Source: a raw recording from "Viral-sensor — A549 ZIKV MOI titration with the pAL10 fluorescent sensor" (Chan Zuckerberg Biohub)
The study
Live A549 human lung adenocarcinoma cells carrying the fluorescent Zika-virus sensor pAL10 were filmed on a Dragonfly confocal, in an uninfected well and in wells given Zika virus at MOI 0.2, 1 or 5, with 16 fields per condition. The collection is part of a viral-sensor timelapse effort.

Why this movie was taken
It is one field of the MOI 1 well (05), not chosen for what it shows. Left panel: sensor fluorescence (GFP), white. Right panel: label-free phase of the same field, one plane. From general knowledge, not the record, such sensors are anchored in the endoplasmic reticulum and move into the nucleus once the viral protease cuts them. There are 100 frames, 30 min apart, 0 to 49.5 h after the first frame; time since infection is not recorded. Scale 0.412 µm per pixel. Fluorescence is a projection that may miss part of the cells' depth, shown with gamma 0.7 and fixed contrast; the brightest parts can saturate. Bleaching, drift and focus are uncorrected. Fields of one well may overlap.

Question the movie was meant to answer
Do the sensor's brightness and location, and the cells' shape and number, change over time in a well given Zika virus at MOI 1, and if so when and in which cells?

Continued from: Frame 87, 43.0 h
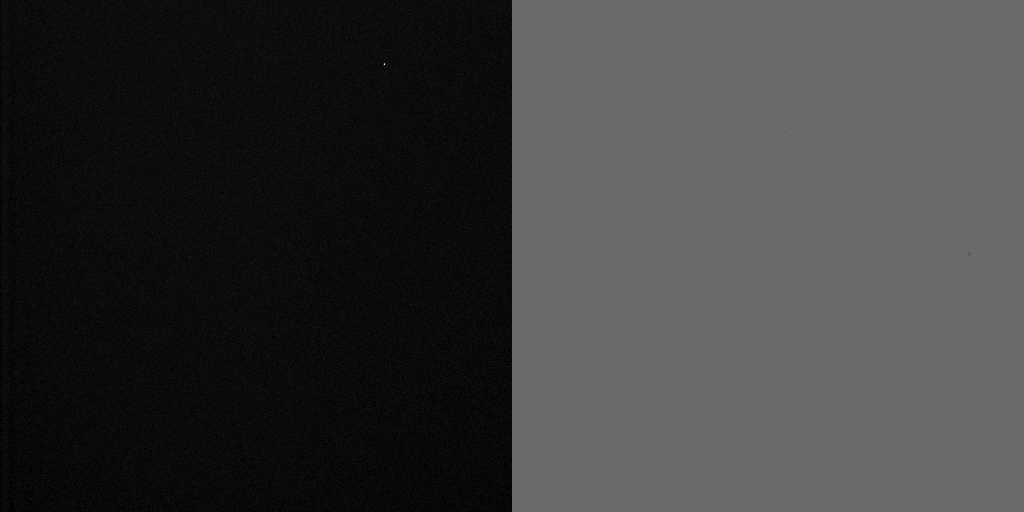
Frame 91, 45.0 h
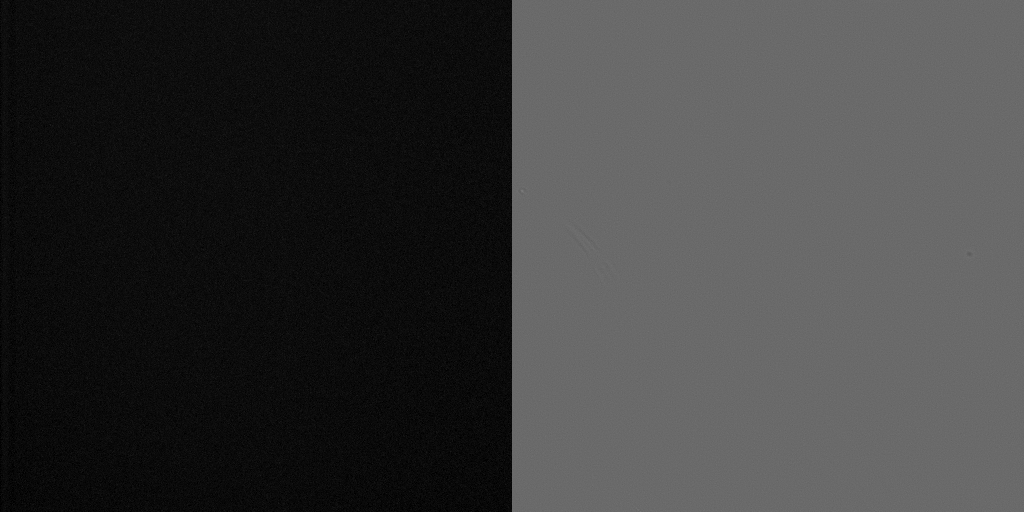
The A549 cells stay out of view from 43.0 to 45.0 h, with no pAL10 in ER or nuclei and no cell border, granule or rounded body in phase, so their response to Zika virus still cannot be read. At 45.0 h a short, streaked object appears in the phase plane, with a fainter, broader one beside it. Both were absent at 44.5 h, have no cell body or nucleus, and show no sensor signal, so they are probably drifting material like that at 42.5 h rather than a cell edge returning. Thin dotted streaks at 43.5 and 44.0 h, and large faint rings at 44.0 h, also fit particles in and out of focus.

Streaks are a little more frequent in these hours than before, but conspicuous ones have come and gone since 4.5 h. Settling or stirred-up medium particles would explain them as well as debris from virus-killed cells, which is only a guess.

The bright point at 43.0 h is gone by 43.5 h, and another at 44.5 h is gone by 45.0 h, as expected for detector events and not sensor-filled nuclei. Cleavage, spread and survival remain unmeasured.

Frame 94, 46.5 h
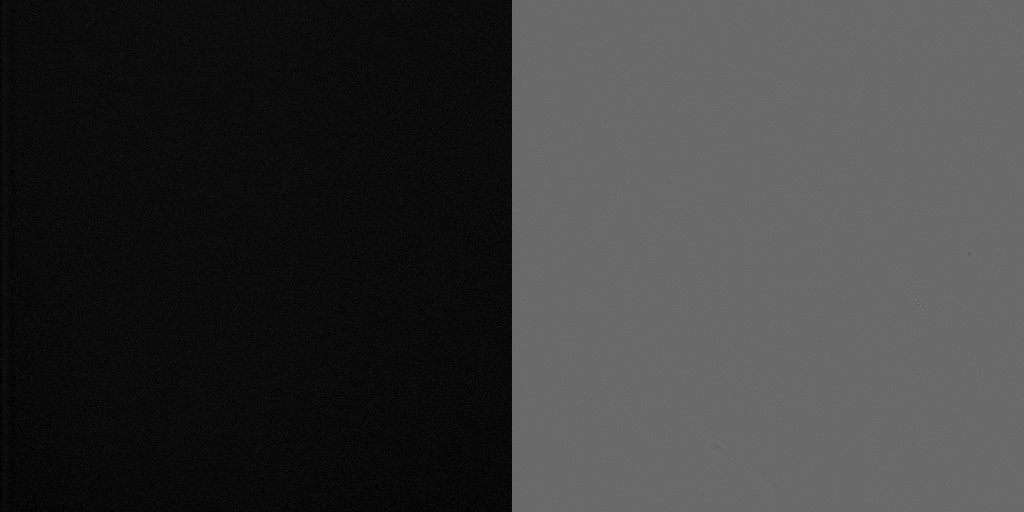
The A549 cells stay out of view from 45.0 to 46.5 h, with no pAL10 in ER or nuclei and no cell border, granule or rounded body in phase, so NS2B-NS3 cleavage and cell survival still cannot be read. The streaked objects of 45.0 h are gone by 45.5 h, which fits drifting material rather than a returning cell edge.

At 46.5 h a short row of evenly spaced dots and a separate streak appear in phase, neither with a cell body or sensor signal. The regular dots resemble the repeated bars of 23.5 h and the dotted rows of 14.5 and 30.0 h, and are probably one small particle moving while the images behind the phase picture were recorded. That again suggests liquid in the imaged volume, with the sheet probably below it.

Several particles in view at once, as at 22.5 and 30.0 h, argue against a single circulating fibre. They could be virus-induced debris, but ordinary medium particles would look the same.

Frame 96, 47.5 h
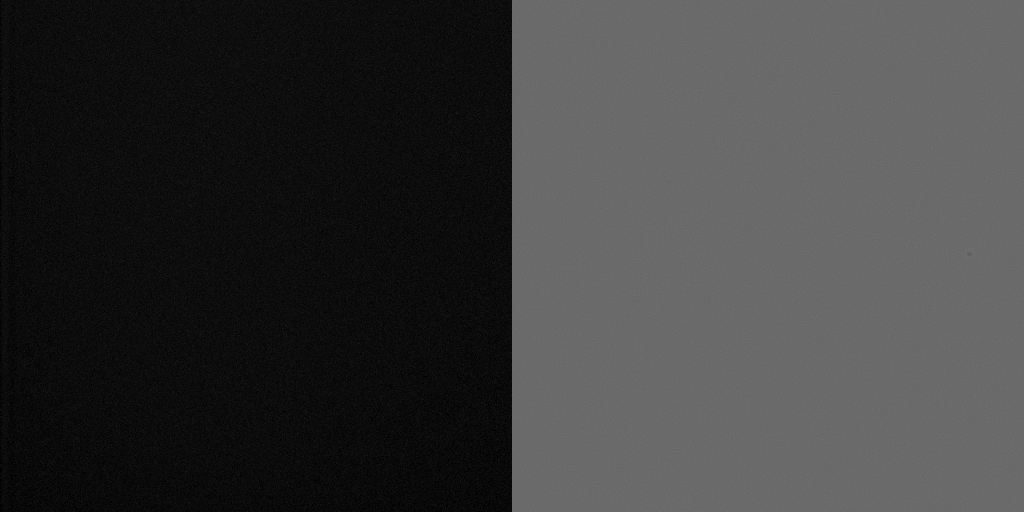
The A549 cells did not visibly change from 46.5 to 47.5 h, because none can be seen: pAL10 stays at noise level with no ER meshwork or filled nucleus, and phase shows no cell border, granule or rounded body. The row of dots and the streak of 46.5 h are both gone by 47.0 h, and only faint traces follow, which fits small particles passing through liquid rather than cells settling or a sheet edge returning.

Loose material therefore is not building up steadily in the imaged volume, so it gives no measure of virus-induced debris. Debris could still collect elsewhere, such as on the well floor. Other fields of this well still hold sensor-filled nuclei at this stage, so infected cells here may also be full of NS2B-NS3 protease or dying out of view, but for this field that remains a guess. This hour is missing data for cleavage, cell number and survival.

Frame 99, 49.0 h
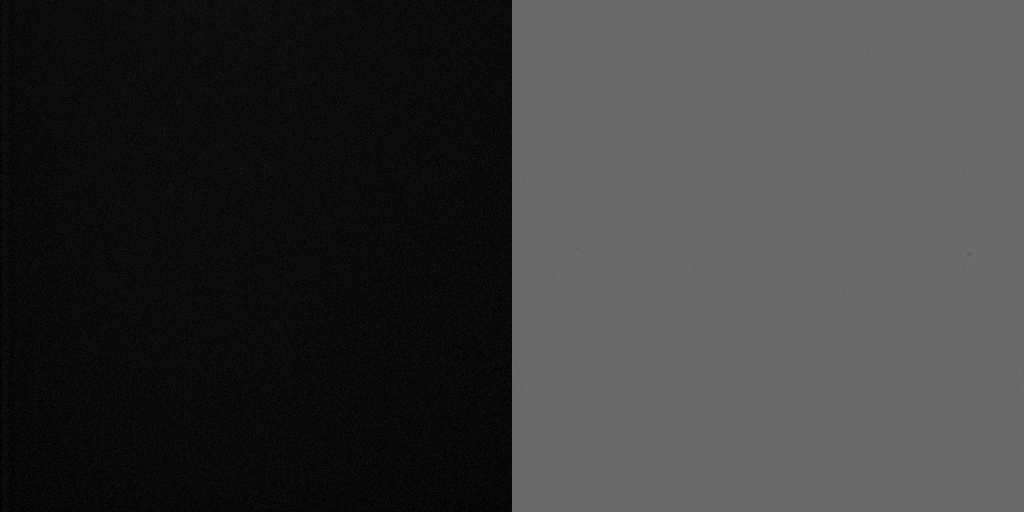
The A549 cells did not visibly change from 47.5 to 49.0 h, because none can be seen: pAL10 stays at noise level with no ER meshwork or filled nucleus, and phase shows no cell border, granule or rounded body. At 49.0 h a thin streak and a broader banded object at the margin of the view appear in phase. Neither has a cell shape or sensor signal, and both fit the drifting particles seen on and off since the first hours.

In this field, the movie supports only the starting state, with uncut sensor in spread, attached cells. Infected cells may since have cleaved their sensor, spread virus or died unseen, but when and in which cells this field cannot say.

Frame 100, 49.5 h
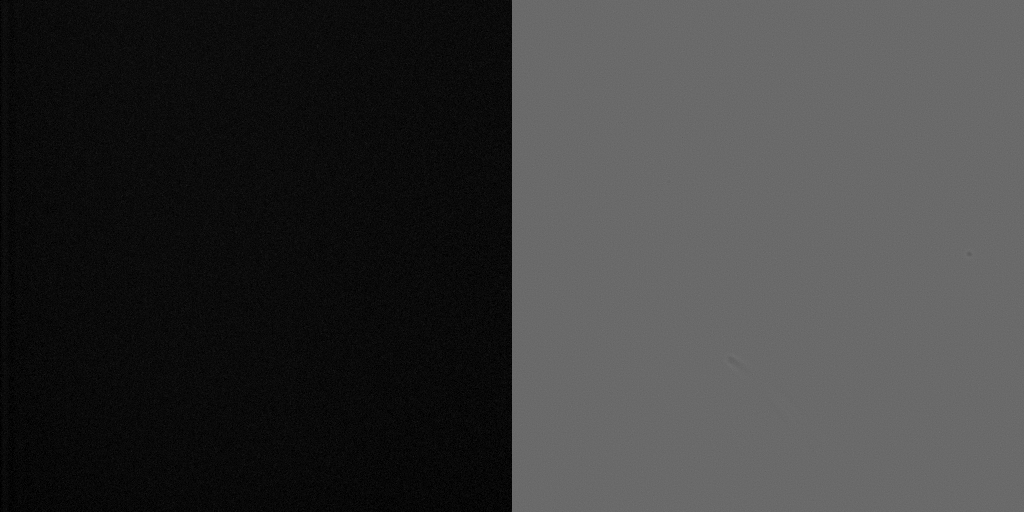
The A549 cells end the movie out of view: at 49.5 h there is still no ER meshwork, sensor-filled nucleus, cell border or rounded body, so their final state under Zika virus cannot be read. A streaked object, absent at 49.0 h, lies in the phase plane with no cell body, nucleus or visible sensor. It has the same slant and curve as the streaks at 39.5 and 45.0 h and is probably another drifting particle. Small streaks were somewhat more frequent in the last ten hours, but conspicuous ones recurred from 4.5 h, so they cannot separate virus-induced debris from ordinary particles.

The sheet never returned to view. Other fields of the same well stay populated to the end, some cells with sensor-filled nuclei and others without, so this loss is a fault of focus or position and not the fate of the well; peeling of this patch alone is not strictly excluded. Only the uncut starting state is measured here; cleavage, spread and survival afterwards remain unknown for these cells.

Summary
A549 cells hold pAL10 in the ER. In sensors of this type, Zika's NS2B-NS3 protease, made at the ER, cuts the anchor so the fluorescent part can fill the nucleus. Nuclear filling would therefore report viral protein production inside a cell.

At 0.0 h the cells form a spread, attached sheet with a free edge, beside a small island. Sensor lies in a cytoplasmic meshwork and rims the nucleus, so it looks uncut. One bright, elongated cell is probably in early mitosis. Expression varies widely between neighbours.

By 0.5 h the whole sheet is gone from both channels, and it never returns through 49.5 h. Four other fields of the same well keep their cells throughout, so this is almost certainly lost focus or stage position, not viral killing; peeling of this patch alone is not strictly excluded. Later, only passing objects appear: small fluorescent ones at 17.5 and 23.5 h, a faint ringed body at 30.0-30.5 h, and curved or dotted phase streaks from 2.0 h to the end. The streaks share one slant and are probably the paths of small particles drifting in liquid. Cleavage, spread, division and death after 0.0 h are unmeasured.

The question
This movie does not answer it. Only the 0.0 h frame shows cells, and it gives a baseline: ER-pattern sensor, variable brightness, and flat cells without widespread rounding.

From 0.5 to 49.5 h (14.5, 27.5, 45.0 and 49.5 h are examples) no cell can be located, shaped or counted. The loss of signal must not be scored as sensor decline or cell death, and the particles do not show virus-induced debris.

Other fields of the same well do answer it in part. Their nuclei are unfilled at 9.0 h; the first fill at about 12-13.5 h in three fields and by about 17.5 h in the fourth. Filled nuclei then stay present to 49.5 h beside neighbours with ER-pattern sensor. An uninfected field showed no filled nuclei at the times examined. This agrees with a similar sensor in A549 cells, which moved to nuclei in infected and not in mock cultures (PMC5850402). These are other cells, so the timing here is inferred.

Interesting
1. One elongated cell at 0.0 h has intense central sensor broken by blunt dark gaps of 2-3 µm, with no nuclear rim. It is probably in early mitosis, with chromosomes excluding ER: a cell with this look in another field divided within 30 minutes. I am fairly confident, but vacuoles in crowded ER remain possible. A live DNA dye would decide.

2. At 0.0 h, dense granules cluster in some cells, beside nuclei or in pointed tips at the free edge, while neighbours have few. They could be lipid droplets, lysosomes, or the lamellar bodies of alveolar type II-like cells. Uninfected cells show similar clusters, so the virus is not needed to make them. Lipid and lysosome dyes would identify them.

3. A small body about 10 µm long lies alone in the open space at 0.0 h, with faint sensor signal matched in phase. It is probably a cell fragment, perhaps left by a migrating or dying cell; autofluorescent debris is possible. Small fluorescent specks also lie beside uninfected cells, so it need not reflect infection. Filming before virus addition, with membrane and death dyes and a sensor-free control, would show its origin.

